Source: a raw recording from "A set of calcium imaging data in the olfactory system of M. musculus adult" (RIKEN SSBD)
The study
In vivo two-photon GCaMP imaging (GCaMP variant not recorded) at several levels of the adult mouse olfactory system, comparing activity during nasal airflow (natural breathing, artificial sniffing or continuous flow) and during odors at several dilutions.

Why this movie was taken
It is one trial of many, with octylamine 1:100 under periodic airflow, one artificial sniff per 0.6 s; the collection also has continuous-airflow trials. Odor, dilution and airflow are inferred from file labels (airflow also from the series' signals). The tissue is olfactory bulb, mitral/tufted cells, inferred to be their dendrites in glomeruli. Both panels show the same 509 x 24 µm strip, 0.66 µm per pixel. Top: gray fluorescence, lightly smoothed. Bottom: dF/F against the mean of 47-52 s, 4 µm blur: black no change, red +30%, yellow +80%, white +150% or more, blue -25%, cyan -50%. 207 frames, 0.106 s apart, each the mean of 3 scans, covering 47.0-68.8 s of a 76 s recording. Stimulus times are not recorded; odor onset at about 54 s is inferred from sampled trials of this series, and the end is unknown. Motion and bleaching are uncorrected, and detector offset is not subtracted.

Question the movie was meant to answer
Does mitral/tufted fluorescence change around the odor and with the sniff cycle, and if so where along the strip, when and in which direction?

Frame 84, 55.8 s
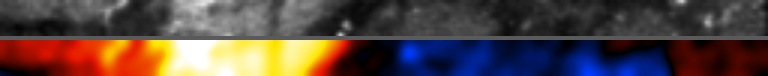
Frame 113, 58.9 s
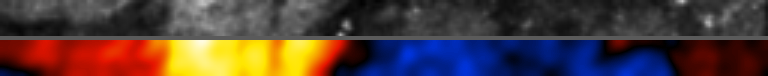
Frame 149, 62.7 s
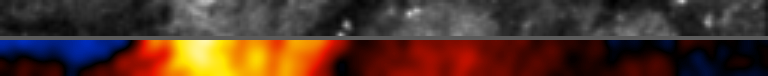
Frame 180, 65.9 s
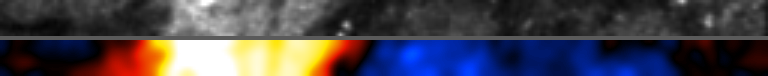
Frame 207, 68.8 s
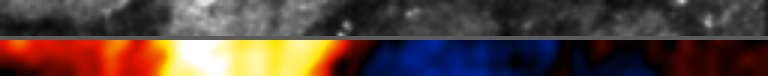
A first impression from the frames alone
The persistent tuft regrows nearly in antiphase: each clean-air pulse appears to turn its drive down. Seen: during odor the fourth tuft crests with the other driven tufts. After offset it drops for about 1 s with little rhythm (the kymograph at its edge shows a broad trough at about 60.7-61.6 s), then regrows to about 150% while cresting as the mid-strip tuft bottoms out. The switch follows the pause rather than a gradual phase drift. Inference: besides timed inhibition or delayed input, clean air could wash residual odor from the nose on each pulse and let it re-accumulate between pulses, so the stimulus itself would be in antiphase. The notes report that continuous flow keeps the tuft high without rhythm, which fits air pulses gating the drive.

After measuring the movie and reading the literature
After odor, one glomerulus dims with each air pulse
In one strip of mouse olfactory bulb, one glomerulus stayed active after an odor ended, and its rhythm flipped: during the odor it brightened in step with its neighbours on each sniff, but afterwards it was dimmest just after they were brightest.

The deciding tests (skipping a pulse, imaging axons, measuring nasal odor, blocking GABA) could not be run, so the cause is untested. All counts come from one glomerulus, two periodic trials and one continuous trial.

A glomerulus is where sensory axons meet mitral and tufted dendrites. Several glomeruli here brighten with each artificial sniff even without odor, as expected from airflow-sensitive input. Octylamine strongly drives one of them, P4.

The first reader's observation holds. During odor P4 crests with the mid-strip tuft M in 16 of 16 independent windows. After offset it falls to a trough near 61.2 s, loses its rhythm, regrows, and is in antiphase in 22 of 22 windows. On 22 of 26 post-offset M crests P4 bottoms 15-115 ms later; the exceptions are the first two in each trial. All P4 pixels sampled flip and none in other tufts do. The phase turns within about 1 s at an amplitude null, while M shows that the air rhythm continues. A still right end excludes motion and flicker. Averaging three scans cannot invert one region alone.

The interpretation is partly supported. In continuous flow P4 regrows to a flat plateau, so the drive needs no pulses. Relative to baseline, late periodic crests (4.9-5.6) are near that plateau (5.2-5.3) while troughs fall to 3.1-3.6, which suggests that pulses subtract. This is not clean: raw crests are 12-13% below the plateau, scaled crests are below it before about 65 s and above it at the end, and all this rests on one continuous trial. The offset trough has the same time with or without pulses, so it is an odor-offset event.

Simple washout is disfavoured. Steady clean air should also wash the nose, yet P4 then exceeds its odor-period mean (137 versus 111 counts). Washout survives if continuous flow was gentle or the odor reservoir large; the record gives neither.

My preferred account is sniff-locked inhibition revealed by a tonic post-odor drive. Its source is unknown: M's rhythm shrinks while P4's grows, and L's is nearly absent when P4 inverts. Delayed excitation, with P4 cresting 0.31-0.44 s after M, and axonal block remain open.

The nearest paper opened, Short et al. (PMC5179112), reports respiration-driven inhibition confining sensory-evoked activity to other parts of the cycle. Left as new is the sign change in one glomerulus within a trial after odor. The presumed source, Iwata et al. 2017, could not be read and may show it.

Skipping one pulse after offset would help decide: inhibition and washout predict P4 stays high, delayed excitation a missing crest. Axon imaging or GABA block would separate the first two.

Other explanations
1. Washout of residual odor by each clean pulse (the first reader's preference). For: right sign. Against: steady clean flow should also wash, yet in the one continuous trial P4 rises above its odor-period mean (137 vs 111 counts) and holds at least 4 s; in both periodic trials it keeps growing for 7 s. The reader counted high P4 in continuous flow as support; it tells against simple washout. Not refuted: flow rates are unknown, and mucus could hold a large reservoir. About 15%.
2. Delayed excitation: each pulse excites P4, which crests 0.31-0.44 s after M. A near-sinusoid cannot separate this from inhibition, and late crests slightly above the plateau favour some of it. Against: the phase flips at an amplitude null, and a pulse-free trial reaches a similar level. About 20%.
3. Sensory-axon effect: pulses push strongly driven axons into block or adaptation, or mechanical and odor transduction interact. Needs axon imaging. About 15%.
4. Contamination, motion, averaging or display: <3%. Frames average 3 scans (0.106 s) against a 0.6 s period, which slightly damps the rhythm but cannot invert one region and not its neighbours; all regions share frames and scan timing. The excerpt starts at 47 s and ends at 68.8 s, so it cannot create the flip, but it hides how it ends. The narrow strip may hide the true inhibiting glomeruli.
5. Odor line leaking between pulses: no stimulus trace. L, also driven by octylamine, does not invert, but may be less sensitive. Under 5%.

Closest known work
Nearest opened: PMC5179112 (passages), Short et al. 2016. Same: respiration recruits inhibition that confines sensory-evoked mitral/tufted firing to periods outside respiratory firing, causing net shifts across the cycle; periglomerular and granule inhibition modelled. Differs: light-evoked input, single units and models. Left as new against it: a sign change of one glomerulus within a trial, after odor offset.
PMC7378796 (passages): sniff-locking in axons, mitral and tufted cells; no post-odor inversion in the passages read.
PMC3578271 (passages): odor-OFF calcium responses in juxtaglomerular neurons; relevant to the offset pause.
PMC3610170 (passages): glomerular calcium modelled as summed sniff responses, offset responses tied to sniff bursts; not an inversion.
PMC3027679 (passages): nasal flow rate reshapes bulbar odor responses in rat.
PMC8127944 (passages) and PMC4672005 (passages): nothing matching in the passages read.
An odor-afterimage paper recalled as PMC3761593 is not in the open collection; a lead only.

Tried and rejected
Slow drift as the cause of the flip: rejected (phase turns in about 1 s at an amplitude null), though a small later drift is real. Loss of air pulses during the pause: rejected (M keeps cresting). Motion, duplicates, saturation: rejected. L as necessary inhibitor: rejected. M as fixed-gain inhibitor: does not fit. Exact equality of crests with the continuous plateau: not upheld; it depends on baseline scaling and time. Antiphase in other tufts: none; L only lags M by about 50 deg. My first draft gave the delay of P4's crest after M as 0.26-0.28 s; direct crest timing corrects it to 0.31-0.44 s.

